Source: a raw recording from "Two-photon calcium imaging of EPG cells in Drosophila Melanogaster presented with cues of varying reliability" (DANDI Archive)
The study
The authors image EPG neurons, the head-direction (compass) cells of the Drosophila central complex, in head-fixed flies walking on an air-supported ball, with a visual stripe and/or wind as direction cues. They ask how cue reliability shapes the head-direction signal and how cues are combined and learned.

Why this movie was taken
It is one of many recordings, not chosen for its content. An adult female (fly 68, 60D05/GCaMP7f) sees a bright stripe rotating in open loop, independent of her turns; its speed, direction and position are not in the file. GCaMP7f brightens with calcium, a proxy for activity. The protocerebral bridge runs across the frame; each half maps the full circle of directions. Top: fluorescence. Bottom: rise above each pixel's 20th percentile in the clip, more smoothed; leftover brain movement also shows there. Two-photon, mean of 12 planes, so depth is lost; 2 volumes averaged per frame, 138 frames, 0 to 29.88 s (about 0.22 s apart). Rigid in-plane motion correction, fixed contrast, no bleaching correction; rotated, possibly mirrored; scale not recorded. Recorded heading (cumulative degrees) stays within about -29 to 22 until 12 s, is 51 at 13 s, peaks at 113 at 16 s and is 48 at 27 s, the last value.

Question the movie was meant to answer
Where along the bridge is EPG calcium raised, and how, if at all, do its position and strength change while the stripe rotates and the fly turns?

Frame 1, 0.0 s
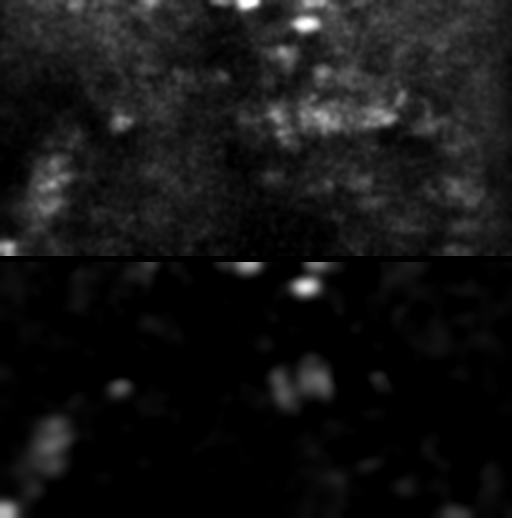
EPG neurons are the fly's compass cells. Known anatomy places their dendrites in wedges around the ring-shaped ellipsoid body and their axons in glomeruli of the protocerebral bridge, filmed here. In other work, recurrent excitation and broad inhibition confine activity to one sector of the ring, which appears as one bump in each bridge half (PMC5440168). Self-motion signals shift this bump as the fly turns, while visual ring neurons tie it to landmarks through plastic inhibitory synapses (PMC12724720). The open-loop stripe breaks the usual link between turning and visual motion, so the recording can ask which input the compass follows.

At the start, EPG calcium is already localized: GCaMP7f is raised at the outer end of one bridge half and in two neighbouring patches near the midline in the other. That pairing fits two copies of a single heading estimate, because matching glomeruli lie roughly one half-bridge apart. The second half also glows farther outward, but that stretch does not rise above its own baseline, so it probably reflects resting fluorescence or indicator level. The compact, very bright spots beyond the bridge may be cell bodies, or other labelled tissue shifted into view by brain movement, so their brightness should not be read as heading. One frame cannot show whether the bump follows stripe or turns.

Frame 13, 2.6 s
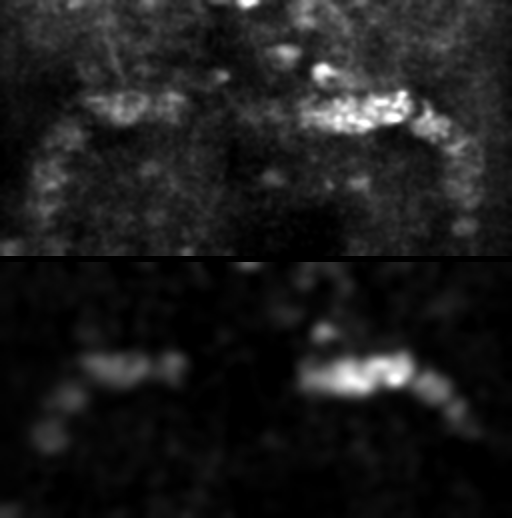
The compass is now moving its heading estimate, after holding it nearly still for about the first second. From 1.3 s EPG calcium spreads outward from the midline in the brighter half, and the innermost patch fades by 2.2 s. In the other half the outer end dims as glomeruli closer to the midline light up. Both copies thus travel the same way along the bridge, as expected if one bump is rotating around the ring.

The bump is also broader, reaching the far arm by 2.6 s. Lingering GCaMP7f signal could stretch its trailing side, but the faint leading glomeruli suggest new recruitment. The brighter half also strengthens, while the other stays weaker, which may partly reflect dimmer glomeruli at that point along its arc.

Recorded heading changes by under 30° here, and the shift is about two glomeruli (roughly 90°), so stripe motion probably contributes, though gain or drift could too. The compact spot beyond the bridge that was brightest at the start is gone by the next frame, so the first frame probably includes brain movement and may underestimate the bump's starting strength.

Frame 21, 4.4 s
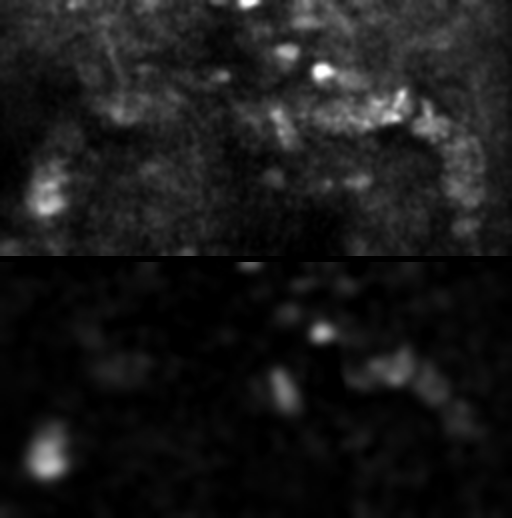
The compass now switches to a different heading estimate instead of continuing to rotate. The broad EPG bump first stays in place, weakening slightly, until about 3.7 s. By 4.1 s, calcium rises at the outer end of the dimmer half and in a narrow strip beside the midline of the other, while the old glomeruli fade where they are. The new pair again fits two copies of one heading, close to the starting arrangement.

The stretch between old and new sites in the brighter half darkens rather than lighting up in sequence, and the lowest part of the far arm, on the other route, stays dark too. That favours a jump over a fast sweep. Probably the moving stripe came to favour another sector through ring-neuron inhibition, and recurrent competition then suppressed the old bump. In other work, stimulating a distant part of the ring makes the bump jump, and in a model the new bump emerges before the old one disappears (PMC9286743). The overlap of the two bumps here fits that, though it may be partly slow GCaMP7f decay. The newly lit sites are few, so the estimate may be sharper, but the old ones are not yet silent. Stripe position is unrecorded, so spontaneous switching remains possible.

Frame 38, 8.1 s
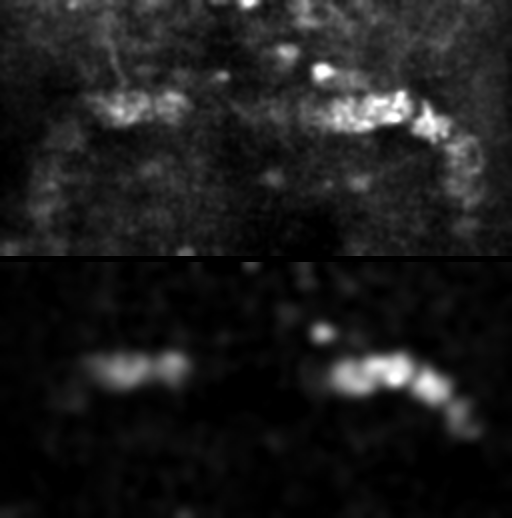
The compass settles on its new heading, then rotates it again. By 5.7 s the abandoned EPG glomeruli have almost lost their calcium, and a second glomerulus beside the midline strip has joined the new bump. This restores the two-patch starting pattern, which stays put until 6.8 s, as expected when recurrent competition leaves one winner.

Between 6.8 and 8.1 s both copies move the same way along the bridge: outward from the midline in the brighter half, inward from the outer end in the other. At 7.4 s intermediate glomeruli are lit in both halves, so this looks like a quick sweep through neighbours, unlike the earlier jump. GCaMP7f also rises and the bump widens, suggesting stronger drive, brighter glomeruli along this stretch, or some smearing by slow decay.

The path resembles the 1.3–2.6 s shift, yet recorded heading rises by about 35° between 7 and 8 s, whereas it fell by about 25° during most of the earlier shift. Turning therefore does not predict the direction of both sweeps. A recurring stripe input is the likelier cause, but without stripe position, drift cannot be excluded.

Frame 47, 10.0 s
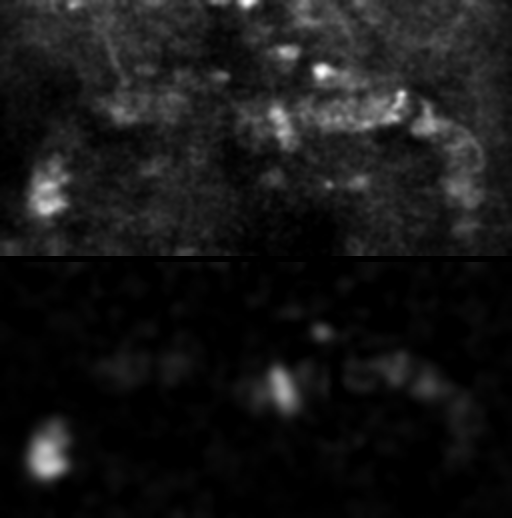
The compass holds its broad bump for about 1.5 s, then jumps again. Until 8.7 s the EPG bump edges onward: calcium rises in the far arm of the brighter half and in the inner patch of the other. It then weakens without advancing further. At 9.6 s the outer end of the dimmer half begins to light up while the old glomeruli are still active. By 10.0 s that end and the strip beside the midline dominate, with only a faint residue at the old sites, perhaps partly slow GCaMP7f decay. As at 4.1 s, old and new bumps overlap and no sequential sweep is visible, which fits competition between two sectors.

Sweep, hold and jump have now recurred about 5.5 s apart while recorded heading stays within about 50°. This strengthens the case for a periodic stripe input, though two cycles are few. Because each half wraps around the circle, the jump may even complete a turn in the sweep's direction, skipping a sector.

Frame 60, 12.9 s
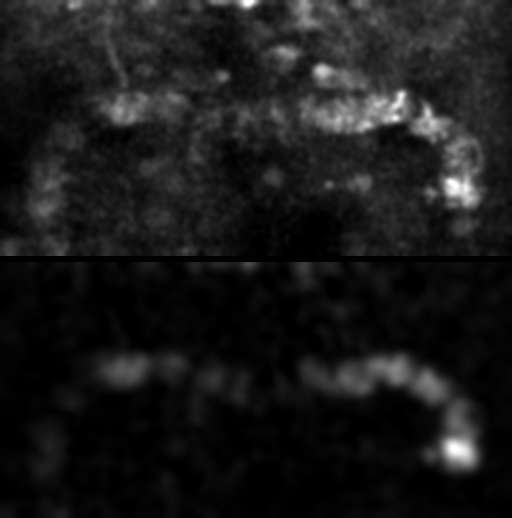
The compass settles on its new heading, then leaves it in a less orderly way than before. By 10.5 s the old EPG glomeruli are nearly dark. Until 12.0 s the bump creeps onward, with calcium beside the midline strip growing to exceed it and activity at the opposite outer end spreading slightly inward.

At 12.4 s the far arm of the brighter half lights while the old pair is still active, and the other half glows faintly near the midline, a match for the same new heading. By 12.9 s the old sites have faded and calcium covers most of the brighter half, strongest at its outer end, with a weaker broad band opposite. Intermediate glomeruli light after the far arm, so this is not a simple outward sweep. Probably several sectors are competing briefly, but a fast, weak step backward across the wrap point could light the sites in much the same order.

The timing extends the roughly 5.5 s rhythm, supporting stripe input. But recorded heading also begins a large change between 12 and 13 s, so self-motion may contribute.

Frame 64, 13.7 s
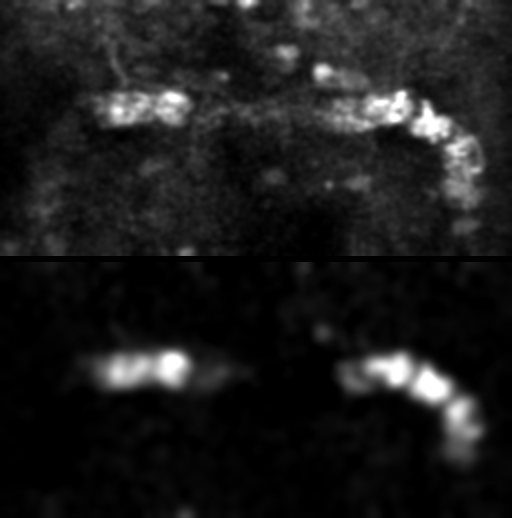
The compass settles on one broad bump, then rotates it onward. By 13.1 s EPG calcium at the outer end of the brighter half has dropped sharply and the innermost glomerulus has gone dark, while the glomeruli between them strengthen. The early far-arm activity was therefore probably a brief contender that lost to recurrent inhibition, or a step in a fast backward shift. So abrupt a drop could also include some brain movement.

From 13.1 to 13.7 s the peak moves about one glomerulus outward and the upper far arm lights as the inner edge dims, while the lower far arm stays weak. In the other half, the patch nearer the midline grows to exceed its outer neighbour, so both copies shift together through adjacent glomeruli. GCaMP7f also rises strongly in both halves, implying stronger drive or brighter glomeruli at this position.

Direction and timing repeat the sweeps near 1.3 and 6.8 s, when recorded heading changed by only about 25–35° and in opposite directions, favouring stripe input. The fly's ongoing heading change could still add to the shift or the gain in activity.

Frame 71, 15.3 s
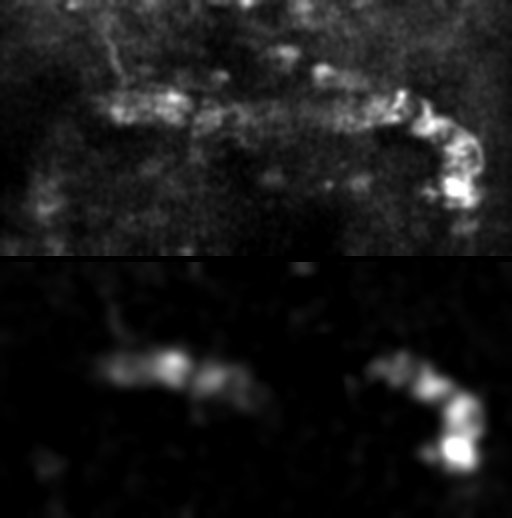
The compass holds its broad bump until about 14.4 s, then rotates it onward again. From 14.8 s EPG calcium surges in the lower far arm of the brighter half, which becomes the strongest site by 15.0 s, while glomeruli nearer the midline fade in order, the innermost almost to baseline. In the other half the outer patch dims as a new patch closer to the midline lights up, so both copies of the estimate move the same way. The peak shifts about two glomeruli in the brighter half, but averaged over both halves the bump moves only about one (roughly 45°). The leading glomeruli brighten as the trailing ones fade, so this is real movement of activity rather than slow GCaMP7f decay alone.

In earlier cycles the bump only edged onward and weakened before jumping. This time it advances farther, in a period when the fly is turning more. However, recorded heading falls from 97 to 71 between 14 and 15 s, against its overall rise, while the bump keeps its usual direction. The advance therefore does not simply follow the turn, and stripe motion or a change in the fly's state could explain it. No jump is clear yet; the faint glow in the dimmer half's outer arm at 15.3 s is too weak to call.

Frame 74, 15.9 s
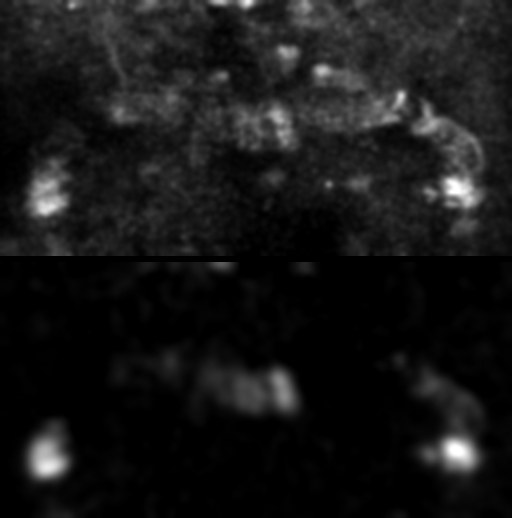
The compass carries its heading estimate across the point where each bridge half wraps around the circle. From 15.5 s the outer arm of the dimmer half lights and brightens steadily, so the faint glow at 15.3 s was the start of this change. In the brighter half, the strip beside the midline rises and stands out by 15.9 s. The far arm and its match, the innermost patch opposite, stay active, while trailing glomeruli fade.

Because the two ends of each half represent neighbouring directions, these four sites fit one bump straddling the wrap point. That makes it plausible that the "jumps" at 4.1 and 9.6 s also completed a turn in the sweep's direction, but the lower far arm and its match stayed dark then, so those jumps did not visibly pass this way. Here the far arm peaked first, so less is skipped; brief competition or slow GCaMP7f decay could still explain the overlap.

The roughly 5.5 s rhythm persists despite the fly's large turn, so a periodic stripe probably dominates the timing, with self-motion perhaps contributing.

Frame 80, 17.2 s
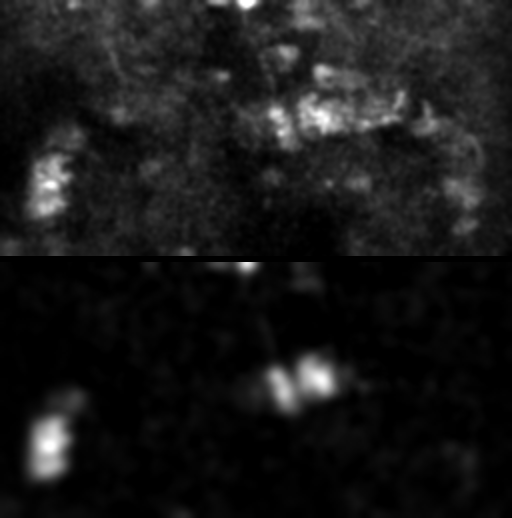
The compass finishes carrying its bump across the wrap point and keeps rotating the same way. EPG calcium in the far arm of the brighter half declines from 15.9 s to near baseline by about 17.0 s, and its match, the innermost patch opposite, fades alongside. The midline strip stays active, and from 16.6 s its outer neighbour lights up, becoming the stronger of the two by 17.2 s. In the other half, activity at the outer end extends inward, with a faint further patch by 17.2 s.

Far arm, strip and neighbour thus peak in order, which makes one bump crossing the wrap point more likely than two rival sectors. Slow GCaMP7f decay probably prolongs the far arm's fade, but the neighbour's rise is new recruitment, probably passed on by recurrent excitation as inhibition silences the trailing sector.

Recorded heading peaked at 16 s, so the fly had stopped turning further that way while the bump advanced, which favours the stripe as the driver.

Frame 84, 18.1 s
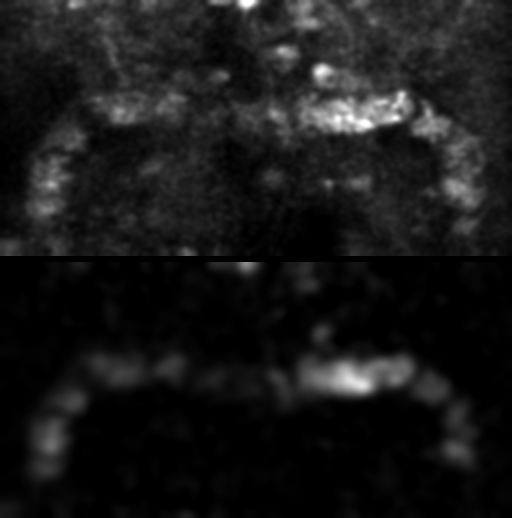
The compass first creeps onward, then abruptly spreads its activity over much of the ring. From 17.2 to 17.9 s the next glomerulus outward in the brighter half gains EPG calcium while the midline strip and the opposite outer end weaken slowly, so the bump is widening at its leading edge. Meanwhile a separate patch brightens in the far arm, ahead of the glomeruli between.

At 18.1 s those intermediate glomeruli light, and the other half glows weakly along much of its length. The strip and opposite outer end drop sharply, and the peak moves about one glomerulus outward. This repeats the early far-arm activity at 12.4–12.9 s, about 5.5 s earlier, so a recurring visual input probably excites or disinhibits a distant sector before competition picks a winner. Weaker inhibition could also let activity spread. So fast a drop outpaces the earlier fading, so brain movement may exaggerate it.

The fly's large turn was under way at 12.9 s but past its peak now, favouring the stripe as the cause.

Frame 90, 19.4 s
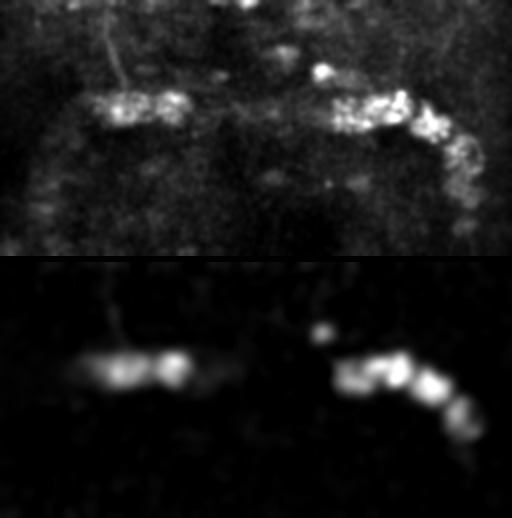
The compass again resolves its brief spread into one bump, then rotates it onward through neighbouring glomeruli. The diffuse EPG calcium at the outer end of the dimmer half fades from 18.1 s, and the far-arm patch, after peaking at 18.3 s, follows by 18.8 s. These two sites are not matched copies but ends that meet at the wrap point, so their joint loss is what recurrent inhibition would produce if it silenced that whole region. The midline strip does not recover, so its abrupt drop at 18.1 s was probably mostly real rather than brain movement.

From 18.8 s the bump's inner edge dims while glomeruli farther out brighten in order, reaching the upper part of the far arm by 19.4 s. In the other half, the patch nearer the midline grows to exceed its outer neighbour, so both copies move together. GCaMP7f rises in both halves as the bump moves, which may reflect stronger drive or brighter glomeruli there, not just slow decay.

This closely repeats 13.1–13.7 s, about 5.5 s earlier. Then the fly was turning strongly; now recorded heading is flat (69 at both 18 and 19 s). A periodic stripe input is therefore the likelier driver.

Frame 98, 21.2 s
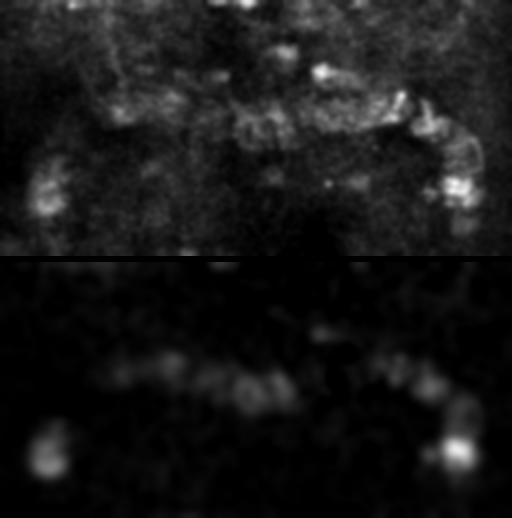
The compass moves its bump into the far arm and starts across the wrap point again. Until 20.3 s it mostly creeps: EPG calcium grows in the upper far arm while the glomerulus at the trailing, inner edge dims, and in the other half a faint patch appears on the midline side. The lower far arm lights at 20.5 s and leads by 20.9 s, as the old glomeruli in both halves drop together, probably silenced by inhibition.

By 21.2 s the outer end of the dimmer half and patches flanking the midline are also lit. As at 15.9 s, these sites and the far arm fit one bump straddling the wrap point. Overall GCaMP7f is about a third weaker than at 19.6 s, from reduced drive during the handover or from dimmer glomeruli near the midline.

The crossing repeats after roughly 5.5 s, in the same direction, while recorded heading stays between 69 and 73 from 19 to 21 s. The passage through the far arm therefore does not require the fly to be turning, which favours the stripe.

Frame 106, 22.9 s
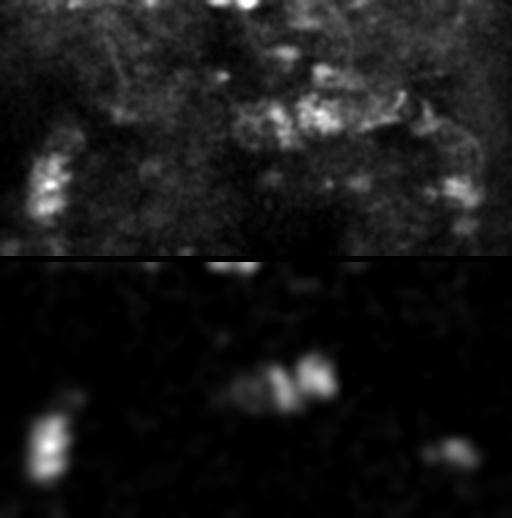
The compass completes its wrap-point crossing and settles into a compact bump that keeps rotating the same way. By 21.4 s the weak EPG glow along the middle of both halves has largely gone, as expected if recurrent inhibition silences the trailing sector. Meanwhile, calcium strengthens at the outer end of the dimmer half and in the midline strip of the other.

The strip leads until about 22.7 s. Its outer neighbour, only faint before, rises sharply from 22.5 s and exceeds it by 22.9 s, while activity in the opposite outer end extends slightly inward. The far arm and its match, the innermost patch opposite, fade overall. The far arm rebounds briefly at 22.2 s with only a faint rise opposite, so the old sector may flicker back for a moment, but this is not a reversal. Slow GCaMP7f decay may prolong the fade, but the neighbour's rise is new recruitment.

This repeats the order seen at 15.9–17.2 s, roughly 5.7 s earlier, again favouring a periodic stripe input, though stripe position remains unrecorded.

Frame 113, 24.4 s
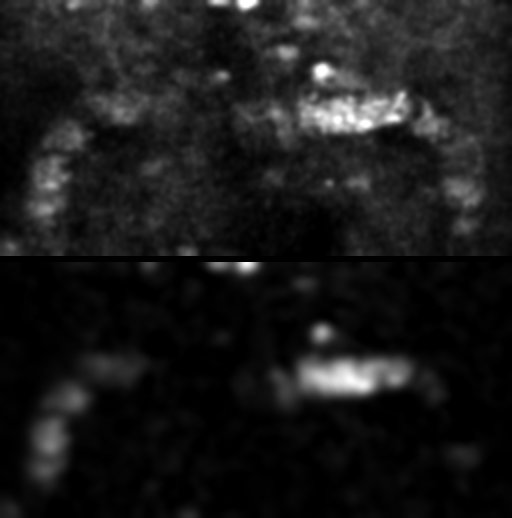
The compass holds its heading estimate for about a second, then rapidly widens its bump and moves it onward. Until 24.0 s, EPG calcium stays in the midline strip, its outer neighbour and the opposite outer end. The far arm flickers, peaking at 23.6 s with only a slight rise in its match opposite, so this is weak evidence for a rival heading.

At 24.2 s the next glomerulus outward in the brighter half lights, and by 24.4 s the band reaches the upper bend as the strip dims. In the other half the outer end fades while calcium extends toward the midline. New sites ahead and losses behind show real rotation, with GCaMP7f decay perhaps adding width. The brighter half gains while the other weakens, but the same imbalance appeared at this stage of earlier sweeps (about 2.4, 7.4 and 18.5 s). It is probably because this copy crosses a glomerulus that is always dim. The far arm and its midline match fade together, as expected if inhibition silences that sector.

This roughly matches the earlier 5.5 s rhythm, but recruitment runs more clearly outward through neighbours than at 12.9 or 18.1 s, so a distant contender is probably not required for the sweep. Recorded heading drops from 87 to 53 between 23 and 24 s, while the bump is held, which again favours the stripe over self-motion as the pacemaker.

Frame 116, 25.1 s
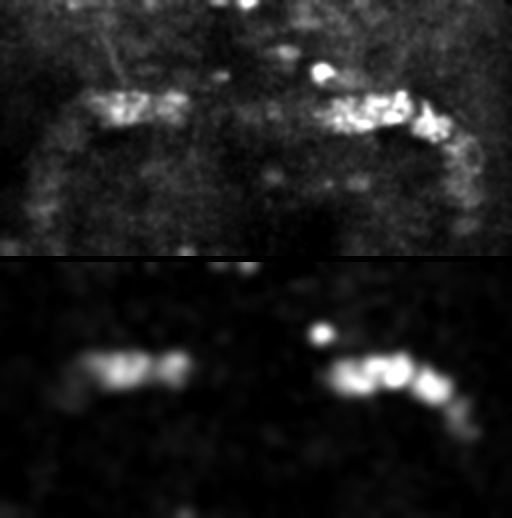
The compass sweeps its bump onward through neighbouring glomeruli, in both copies together. In the brighter half, EPG calcium drains from the inner edge while the glomerulus at the upper bend climbs from faint at 24.4 s to among the strongest at 25.1 s, when the upper far arm also starts to light. In the other half, the outer end fades almost to baseline as a patch nearer the midline strengthens, joined from 24.9 s by another still closer in. GCaMP7f rises in both halves, but the second copy still carries only about a third of the total, as it did at 24.4 s. This share has been similar at this part of each earlier circuit, so glomerular brightness or sampling explains it better than a change in drive.

The shift is roughly 80° in 0.65 s, or about 120° per second, twice the average pace of one circuit per 5.5 s or so. If the stripe turns steadily, the bump probably lingers where recurrent excitation or learned ring-neuron inhibition favours it, then catches up. Uneven stripe motion could also explain this. Self-motion is less likely, since recorded heading changes by only about 6° from 24 to 25 s.

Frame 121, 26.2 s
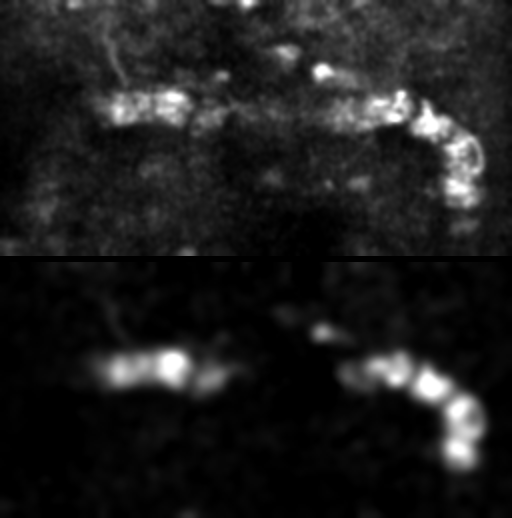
The compass keeps rotating its heading estimate, now passing it step by step into the far arm. EPG calcium rises first in the upper far arm (25.3–25.7 s), then in the lower far arm, which is just visible at 26.0 s and strong by 26.2 s, while the innermost lit glomerulus fades steadily. In the other half, the patch nearer the midline overtakes its outer neighbour, and its next inward neighbour lights from about 25.7 s. Leading glomeruli thus join almost together in both halves, as expected of two copies of one bump.

The trailing glomeruli fade slowly, leaving the bump broad. GCaMP7f decay probably contributes, but inhibition may also not yet have silenced that sector; at 20.9 s the old sites dropped faster. The outer end of the dimmer half and the midline strip remain dark, so no wrap-point crossing has begun.

The bump last entered the lower far arm at 20.5 s, so the roughly 5.5 s rhythm holds while recorded heading barely changes (59 to 57 from 25 to 26 s). That again favours a periodic stripe input.

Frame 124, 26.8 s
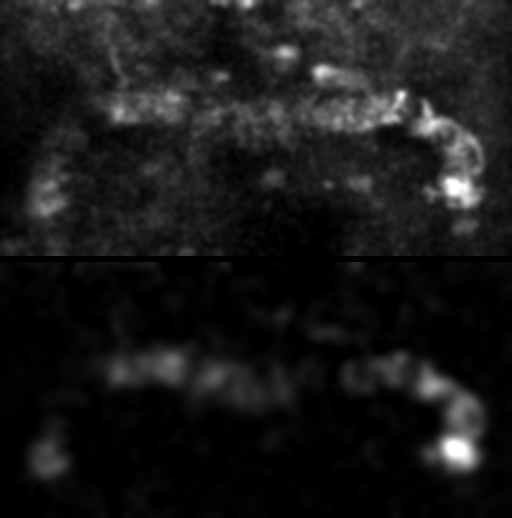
The compass begins another wrap-point crossing, letting go of the trailing side of its bump before the new side is strong. The trailing glomeruli, which had been fading slowly, lose EPG calcium quickly in both halves from 26.4 s, while the lower far arm stays bright and becomes the clear peak by 26.8 s. At the same time the outer end of the dimmer half lights faintly at 26.6 s and clearly at 26.8 s, and weak activity spreads to its innermost glomeruli, the far arm's match.

Inhibition probably silences the old sector as drive shifts onward. A bright spot beyond the bridge also fades, so brain movement may exaggerate the loss, but uniform dimming cannot explain the new outer-end signal. The midline strip, that end's match, is not yet clearly lit, so the copies are briefly unequal.

The handover comes about 5.6 s after the one at 20.9–21.2 s and is similarly weak overall, again favouring a periodic stripe input.

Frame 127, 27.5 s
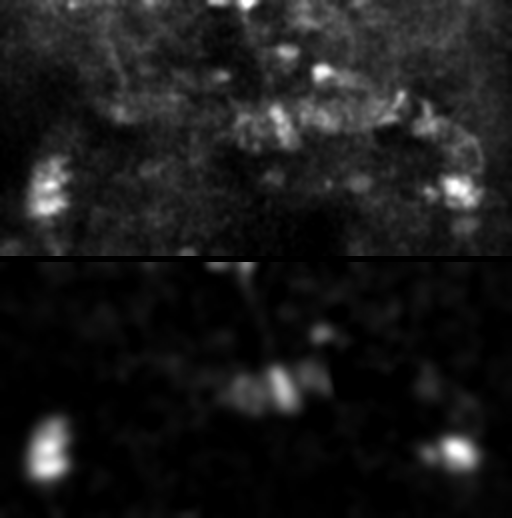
The compass brings its bump onto the wrap point, and the two copies match again. From 26.8 to 27.0 s the trailing EPG glomeruli keep fading in both halves while the new side barely gains. At 27.3 s the outer end of the dimmer half brightens sharply, together with its match, the midline strip, and both strengthen by 27.5 s. The strip's delay at 26.8 s was therefore brief, perhaps because it was still near threshold.

The lower far arm stays bright, dimming only slightly, and its match, the innermost patch opposite, remains lit. These four sites fit one bump straddling the wrap point, although slow GCaMP7f decay may prolong the far-arm signal. The intermediate glomeruli are nearly dark, so inhibition has probably narrowed the bump. The strip's outer neighbour also glows faintly, but a spot beyond the bridge brightens too, so brain movement may contribute.

The strip crosses half its usual height at about 27.2 s, after doing so at 15.7 and 21.2 s. The intervals are therefore 5.5 and 6.0 s, a fairly regular rhythm that still favours a periodic stripe input.

